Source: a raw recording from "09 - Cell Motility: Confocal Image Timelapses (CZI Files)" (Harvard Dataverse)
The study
Cells carrying a constitutive red reporter were imaged hourly in hydrogels in three conditions, Control, Stiff and CondMed (inferred: untreated, gel stiffening, conditioned medium), with three gels each and three fields per gel, in four sessions. Species, cell type, gel composition and treatment timing are not stated.

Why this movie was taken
It is one of many recordings made for cell tracking; this is Stiff, gel 2, field 1, in the last session. Left (grey): red reporter, maximum projection of 27 confocal planes (nominal step 5.67 µm). Right: the same signal in red over brightfield (middle plane only), used by the authors to track gel drift. 10 frames, 1 h apart, labelled hours 65-74 (file clocks suggest up to 1 h earlier; hour 0 is undefined). 10x/0.30; field 639 µm, 1.07 µm/pixel. The projection hides depth; drift in xy and focus is uncorrected, so motion shared by the whole field is gel or stage drift, and cells may brighten or fade by changing depth. Contrast is fixed within the movie, and the brightest parts saturate. Cells lacking red may lie outside the imaged depth. Large round outlines are unidentified.

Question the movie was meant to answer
Do cells in this gel move or change shape over 9 h, once shared drift is discounted, and how?

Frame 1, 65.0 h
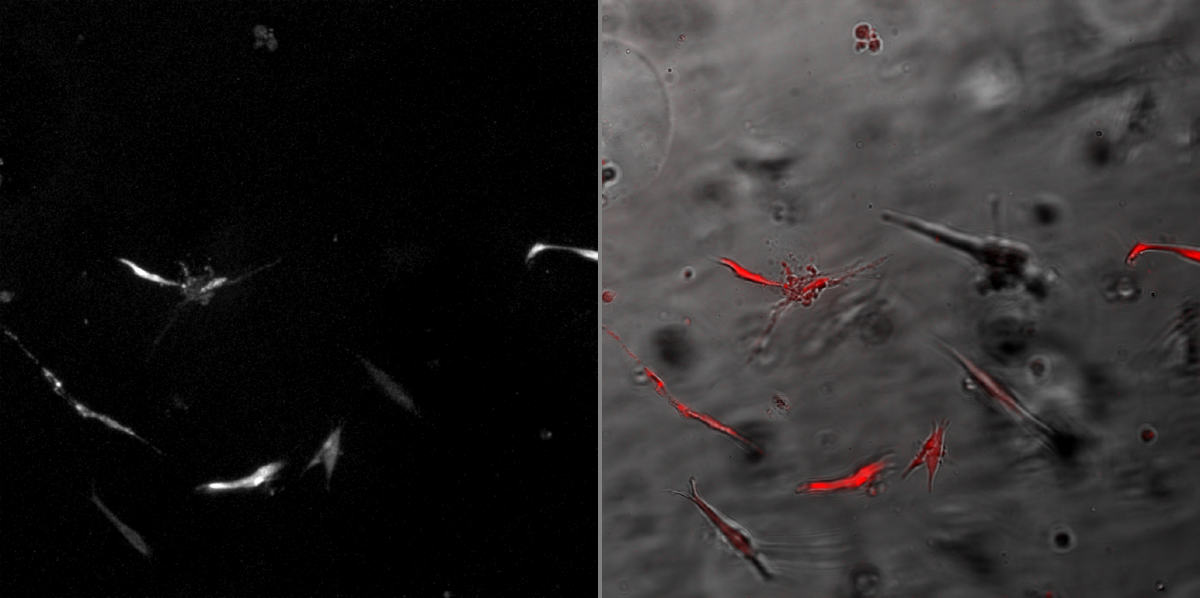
These are probably mesenchymal cells, perhaps fibroblasts, embedded in a three-dimensional hydrogel; the spindle shapes suggest this, though the cell type is not stated. In other 3D matrices, such cells extend protrusions, grip adhesion sites through integrins and pull with actomyosin. In a tight mesh they usually advance only as they degrade or deform the network, so stiffening can strengthen adhesion and tension yet also confine them. The constitutive reporter reveals cell bodies, not signalling, and the hourly series asks whether they migrate or merely reshape.

By 65 h the cells have already spread: several are spindles about 100 µm or longer, and a thin one at the left spans roughly 200 µm, so the gel permits elongation. A smaller cell beside a bright spindle sends out several short prongs at both ends, perhaps probing more than one direction. Reporter brightness differs greatly between cells, probably through expression level as well as depth. One cell with long, thin arms has a beaded, granular centre surrounded by small labelled spheres; it may be blebbing or fragmenting, or lying against debris from another cell. A separate cluster of round labelled bodies is probably the remains of a dead cell. One frame cannot show movement.

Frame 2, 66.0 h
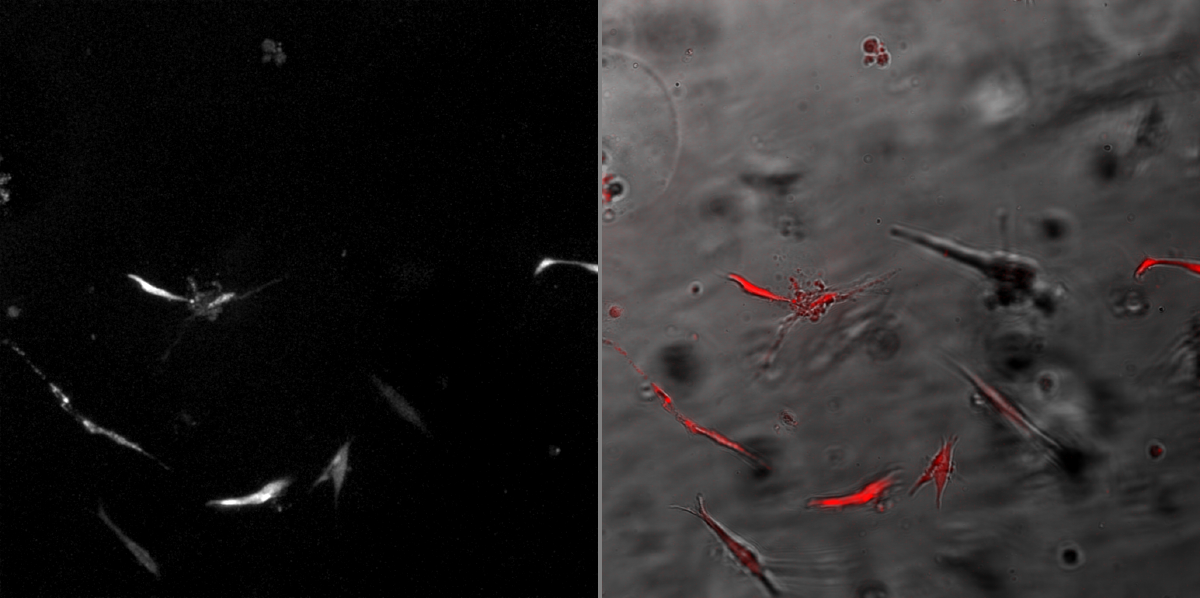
The cells are mostly holding their positions, while the bright spindle starts to thin at one end. Nearly everything, including the cluster of round remains near the top, shifted together by about 18 µm, so this is gel or stage drift rather than migration. What remains is mostly an ordered stretch: objects across the field move apart by about 0.5% along one axis, carrying the cells with them, perhaps as the gel swells or relaxes. In the bright spindle's end away from the pronged cell, reporter signal falls to roughly 60% of its earlier level relative to the body, while the thin tip stays put. Cytoplasm is probably draining from that end, as under contraction, though a tilt in depth could look similar.

The granular cell keeps its arms, and the small spheres around its centre keep nearly the same arrangement. Blebs in other cells typically form and retract within minutes (PMC4632591), so this weakens the blebbing idea and favours stable fragments or debris, perhaps stuck to the cell. The pronged cell keeps its main lower prongs, without clear extension or retraction. More granular labelled material has entered at the left edge, as the drift would bring in.

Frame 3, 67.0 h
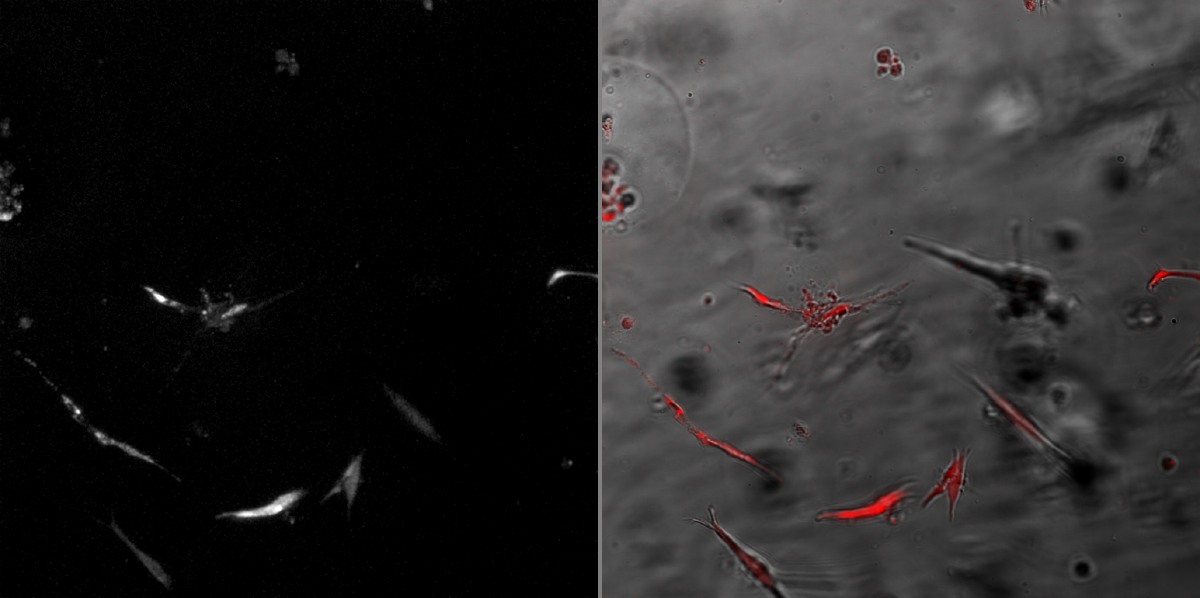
The granular cell, or a separate spindle touching it, is now changing. The brightest arm was smooth and continuous an hour ago; its signal has now broken into uneven beads, its root beside the granular centre has lost more than half of its signal, and its tip lies about 5 µm closer to that centre after drift is subtracted. The granular centre and the pronged cell dim by only about a tenth, so a field-wide loss of signal cannot explain the break. Probably the arm's cytoplasm is pinching into beads or leaking away, as in a degenerating cell, though cytoplasm flowing along a retracting arm is possible. This brings fragmentation back as a possibility after the last note leaned toward stable debris. The faint lower arm is also patchier, but general dimming could do that.

The bright spindle's far end has thinned again into a slender taper, with its tip still in place, so that end is probably losing cytoplasm without letting go of the gel. The long thin and pronged cells keep their shapes and spacing within a few micrometres. The common shift of about 18 µm is drift again, which also brings more labelled round clusters into view at the edges. The intact cells still show no clear migration.

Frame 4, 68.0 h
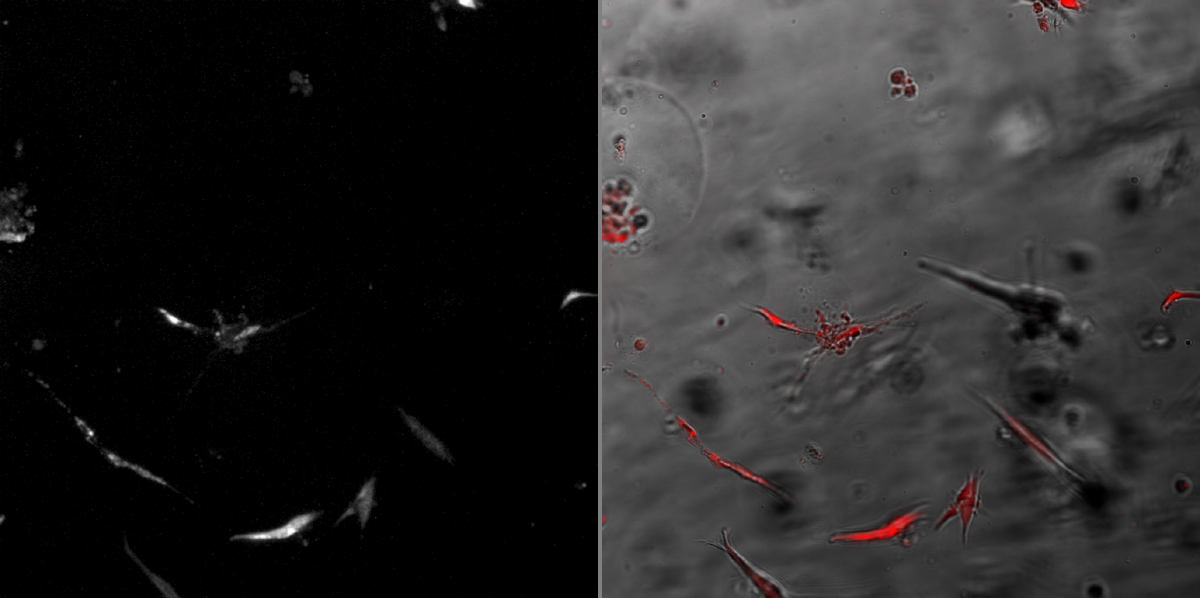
The intact cells are still holding their ground, and the granular cell's decline has paused. Everything in view, including the round remains, shifted together by about 27 µm. With that drift subtracted, the bright spindle, long thin cell and granular cell keep their spacing and lengths within a few micrometres. Attached cells in balanced tension, or confined by the gel, would look like this. The movie cannot tell these apart.

In the granular cell, the beads and faint gap along the brightest arm persist, but the tip has drawn no closer to the centre and the small spheres keep their places. This weakens ongoing retraction or rapid breakup. The arm may be a stable remnant after an earlier injury, or part of a separate cell. The pronged cell's lower prong looks shorter in the reporter projection, yet brightfield still shows its full length, so this is probably dim signal rather than retraction.

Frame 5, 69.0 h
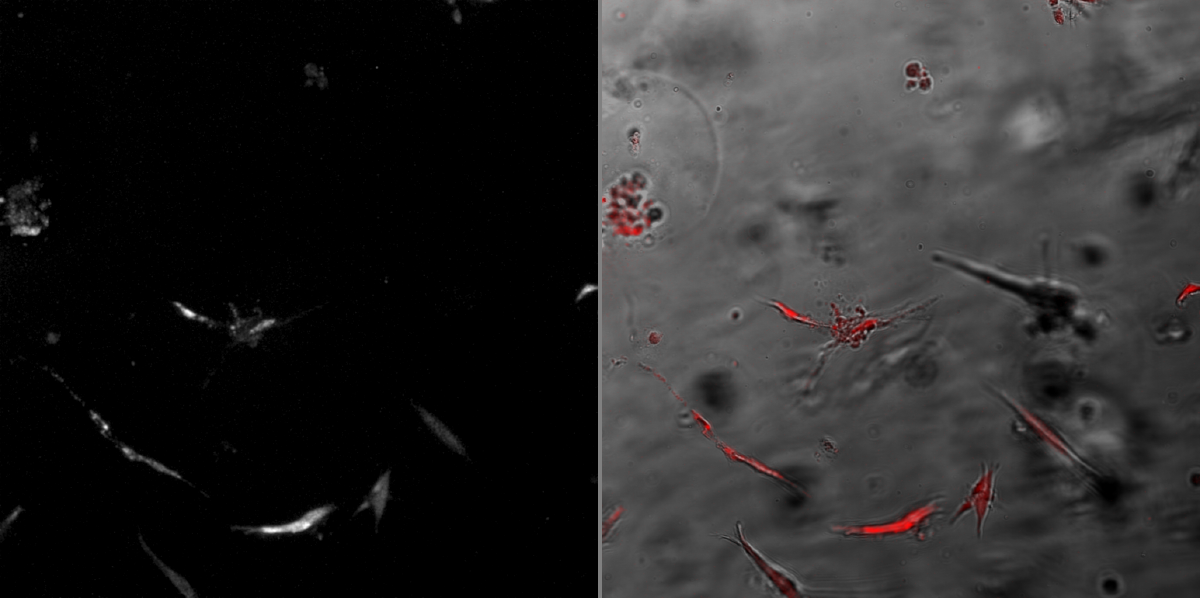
The bright spindle cell is now reaching outward from the end that had thinned in earlier hours, while its body stays anchored; this is the clearest protrusion by an intact cell so far. After about 18 µm of shared drift is removed, its bend and the end nearer the pronged cell stay in place. From the opposite end, a thin, dim process reaches roughly 15 µm beyond the earlier tip, which remains beside it as a short stub, so the end looks forked. The process appears in both the reporter projection and brightfield. It was absent in earlier hours, when labelled cells were generally brighter, so better detection of an old process is unlikely. Probably actin assembly is pushing a narrow extension through the gel or along an existing gap, and cytoplasm is following it. This is a change of shape, not migration.

The pronged cell keeps its prongs and the granular cell keeps its outline. Reporter signal along the granular cell's thin arms is weaker, but other dim cells look fainter too, so this is not good evidence of further degeneration.

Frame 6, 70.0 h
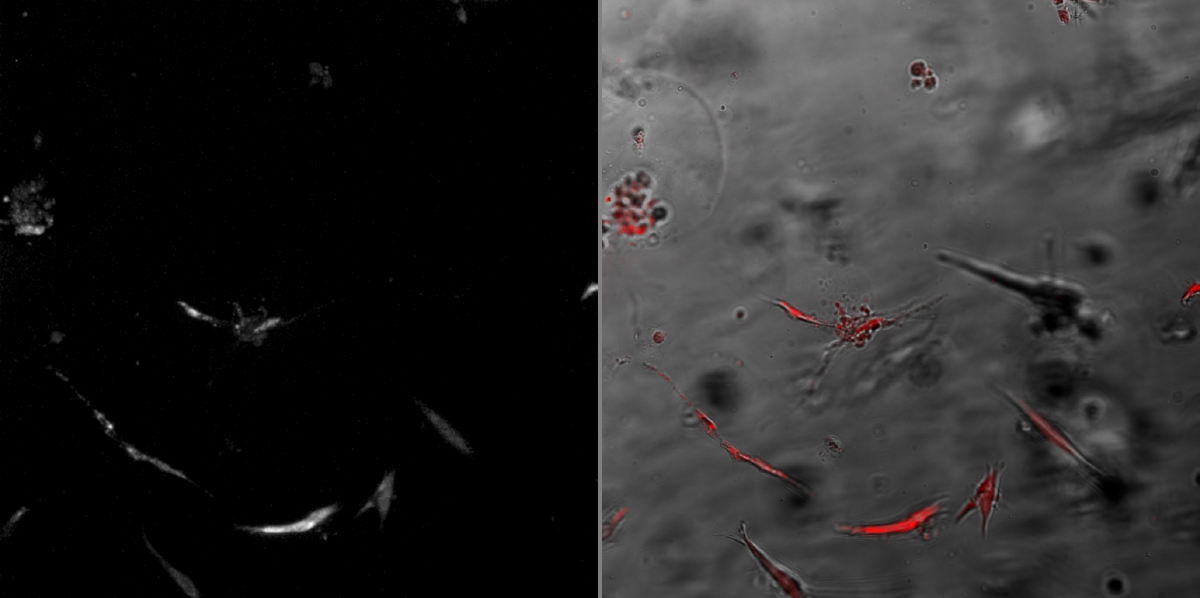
The bright spindle is refilling the end that carries its new process, although the process itself advances no further. Shared drift is only about 5 µm this hour, so this is a cleaner test for migration. Once it is removed, the process keeps its reach and the cell's bend and opposite end stay in place. Just behind the older tip, reporter signal rises from about a quarter to half of the level in the body, even though the field as a whole dims. Cytoplasm is probably flowing back into the end that had thinned, which suggests the protrusion has gripped the gel or a contraction there has relaxed; a small change of depth is possible. In synthetic gels, dermal fibroblasts elongate, attach, move the body and then release the rear (PMC3857815), and no rear release follows here.

The pronged cell keeps its prongs. The granular cell keeps its spheres and broken arm, which dims only about a tenth more than the centre, so this favours a remnant changing slowly over active breakup. The long thin cell's faint far tail has lost some reporter signal, but traces remain near its previous end. With other cells dimming too, this is probably weaker detection, not clear retraction.

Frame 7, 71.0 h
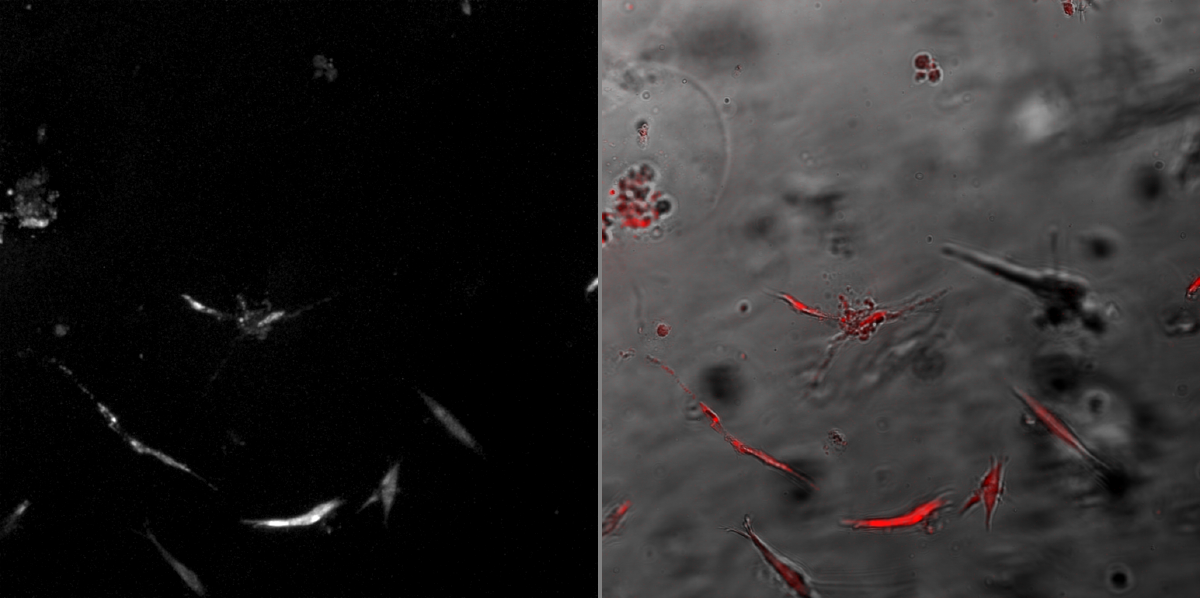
The cells are still anchored, and the thin arms and tails that seemed to be fading turn out to hold reporter-bearing cytoplasm. Once about 8 µm of shared drift is removed, the bright spindle keeps both ends and its bend, so its process has now held for two hours without pulling the body after it. A stable grip on the gel would look like this, as would a blocked extension.

Reporter signal has returned along the granular cell's side and lower arms and the long thin cell's far tail, while the pronged cell and other dim cells also look brighter. Background speckle rose too, and the same rise at this hour occurs in other gels and conditions of the session, so this is better signal detection rather than new protein or regrowth. The earlier dimming of these arms was therefore weak evidence of cytoplasm leaking or retracting. The dim spindle on the right gains more than its neighbours, and so does a fragment of debris beside it. A reporter change inside the cell would not brighten the debris, so both have probably moved closer to well-imaged depth. The granular cell's spheres and arms keep their layout, again showing no active breakup, though persistence alone does not prove it is alive.

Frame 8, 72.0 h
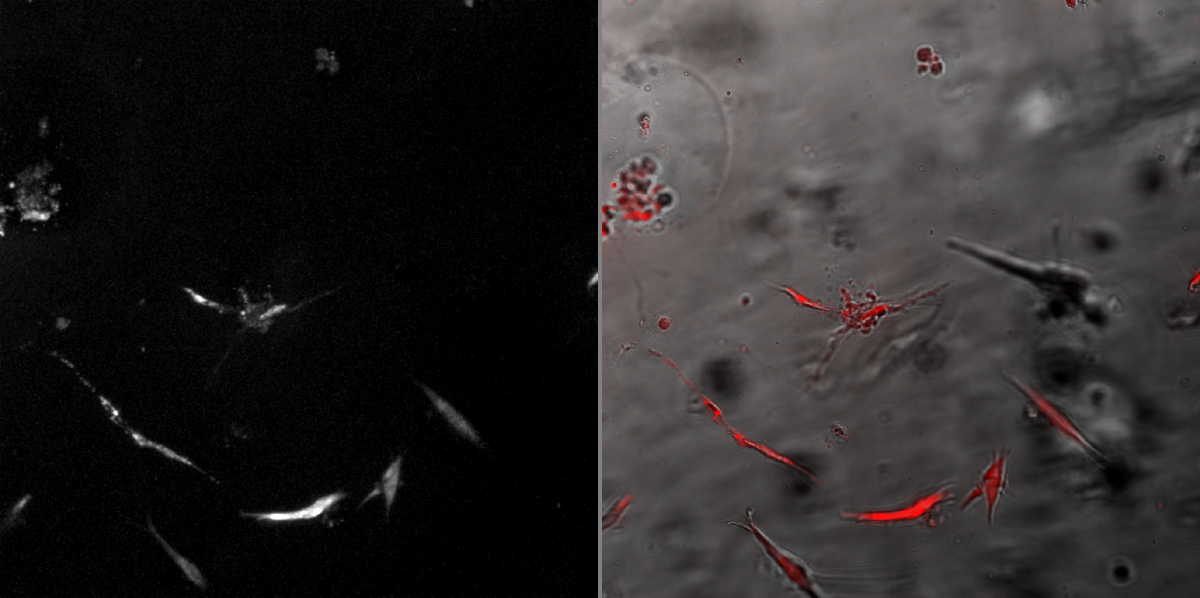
The intact cells are still anchored, and the dim spindle on the right gives no sound evidence of creeping. About 8 µm of shared drift is removed by comparison with the granular cell and nearby debris. The spindle's labelled body then stays in place to within about half a micrometre. Its faint upper-left end is traceable a few micrometres farther in the reporter projection, but the cell is also brighter this hour, as are the pronged cell and most others. In brightfield the same arm reaches farther than an hour ago, but only as far as it did in the first hours, so it probably came back into clear view rather than grew. The cell's brightfield outline has also changed gradually, as a slow change in depth would cause.

The other cells hold too. The bright spindle's process persists for a third hour without its body following, the pronged cell keeps its prongs, and the granular cell's spheres and arms keep their layout, again suggesting no active breakup. Anchored, spread cells would look like this, whether held by adhesion or by the mesh.

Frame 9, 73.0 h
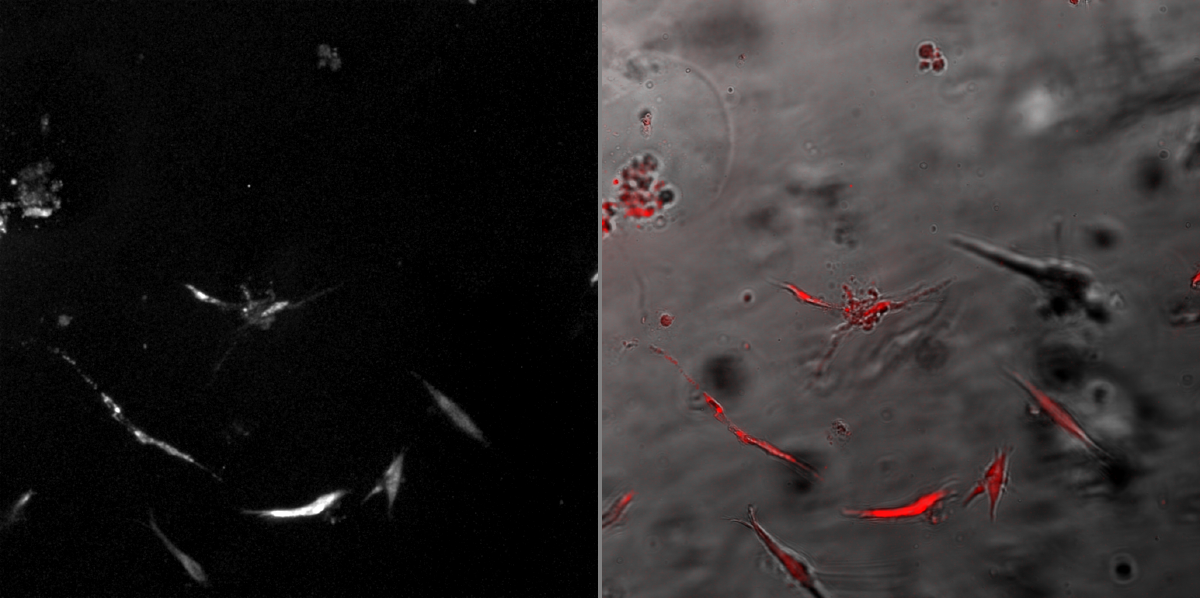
The dim spindle on the right is changing at one end while its body stays still, so it is reshaping rather than migrating. Shared drift is only about 4 µm this hour, judged from the round remains and the granular cell. Beyond that, a faint patch of reporter signal now lies about 10 µm past the earlier end of the signal on the upper-left arm, with a dim gap between, while the labelled body moves by less than a micrometre. Brightfield already showed the arm extending that far in the first hours, and overall brightness rose only slightly this hour. Probably a little cytoplasm has moved out along an existing arm, or the arm has tilted into better-imaged depth; new extension driven by actin is less likely.

The other cells remain anchored: the bright spindle keeps its process for a fourth hour with no following body, and the long thin, pronged and granular cells keep their layouts to within a few micrometres.

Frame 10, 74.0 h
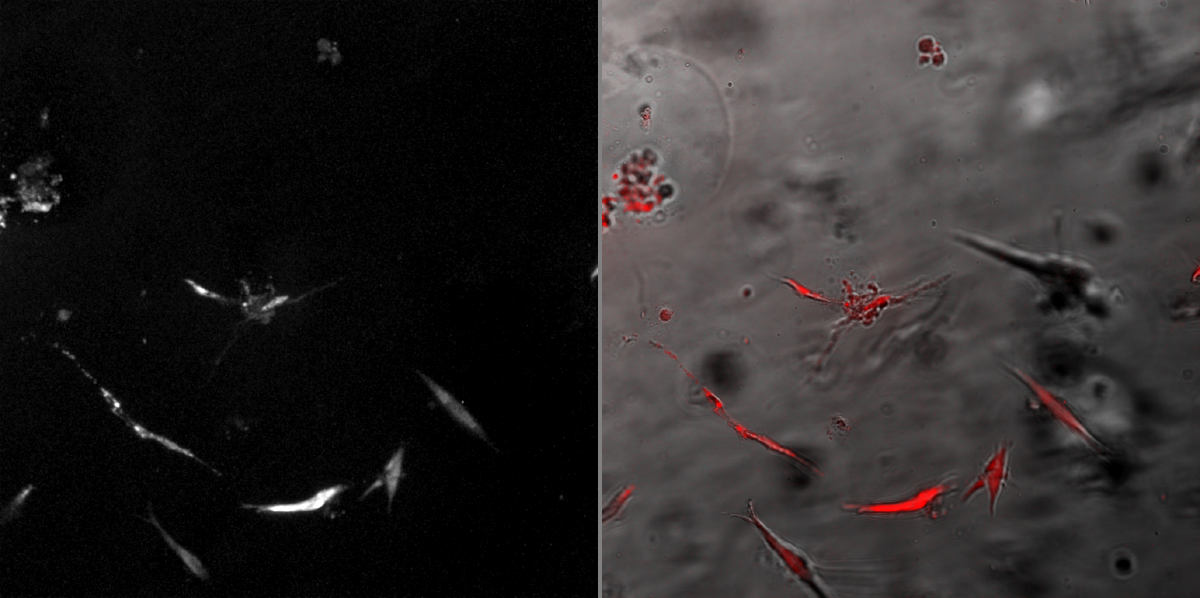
The dim spindle again changes only at its ends. After about 5 µm of shared drift is removed, its body has not moved measurably. The faint patch on its upper-left arm is gone, so the signal ends roughly 5 µm back, yet the gap behind the patch has filled. At the opposite end, a thin trace of reporter now shows about 10 µm farther out. Cytoplasm shifting within existing arms could do this, as could a small tilt, and steady migration would not.

The bright spindle keeps its process for a fifth hour without its body following; the short stub of the older tip beside it still gives that end a forked look, as at 69 h. The pronged, long thin and granular cells keep their layouts.

Over these 9 h, the field drifts and stretches by nearly 2% along one axis, and once both are removed the cell bodies stay within about 4 µm of where they began. The changes are at cell ends. This fits strong adhesion or confinement by the gel, but this movie alone cannot credit stiffening.

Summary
These cells, probably fibroblast-like, live embedded in a gel. In other 3D matrices such cells push out protrusions by actin assembly, grip through integrins and pull with actomyosin, advancing only when grip, tension and network resistance allow. By 65 h they had already elongated, so the gel permits spreading. Afterwards the intact cells held their positions while the field drifted together, fastest before 69 h, and stretched by nearly 2% along one axis. The bright spindle was the most active cell: the end away from the pronged cell thinned from 65 to 67 h, sent out a thin process about 15 µm long at 69 h beside the older tip, and refilled by 70 h. The process stayed to 74 h without the body following. The dim spindle on the right changed only in faint signal along existing arms. A granular cell, or remnant with a spindle touching it, developed a beaded arm by 67 h; the arm then dimmed slowly to about 70 h but did not break apart. Reporter signal fell to 70 h and rose from 71 h in other gels and conditions too, so most fading and return of thin arms is a detection effect.

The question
Yes, cells change shape, but the intact cells that can be followed do not migrate measurably in the plane. With shared drift and stretch removed, their bodies end within about 4 µm of their starting places. The bright spindle's process is present at 69–74 h but absent at 65–68 h, when most cells were as bright or brighter, so it is a real extension. The dim spindle's body stays put; its end changes may be cytoplasm moving, tilt or depth change. Movement in depth, and excursions reversed within an hour, could be missed. In one Control recording, labelled cells also kept their places to within about 6 µm over the same hours, and cells in one CondMed recording showed no obvious migration. Stillness at this stage is therefore not distinctive of Stiff, although a few fields cannot exclude a modest difference.

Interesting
First, the bright spindle thins an end, protrudes from it and refills it, yet never brings up its rear. This could mean that protrusion is uncoupled from rear release or that the tip is blocked. I am fairly sure of the sequence, but unsure why. Paxillin and actin imaging with tracer beads, followed by protease or myosin inhibition, would separate grip from confinement.

Second, the granular cell keeps its spheres for nine hours and its arm stays beaded after 67 h. It could be a long-lived dead remnant retaining reporter, or an injured living cell with a neighbour attached. I favour a remnant, with moderate confidence; viability dye, annexin V and a membrane marker would test this. If it is dead, automated tracking would count it as a non-moving cell.

Third, this gel stretches, fastest in the first hours, and one field from each of the other two Stiff gels also stretches, by about 1–2%. Two Control fields and one CondMed field instead shrink slightly, by under 0.5%. Stiff gels may be swelling or relaxing during the session, with moderate confidence; gel position, bending or temperature could contribute. Beads at several depths, with and without cells, would tell. Fine striations beside the lower-left spindle might be gel creases from cell pulling, but this is uncertain. Trackers that subtract drift alone would read the stretch as small outward cell movement.

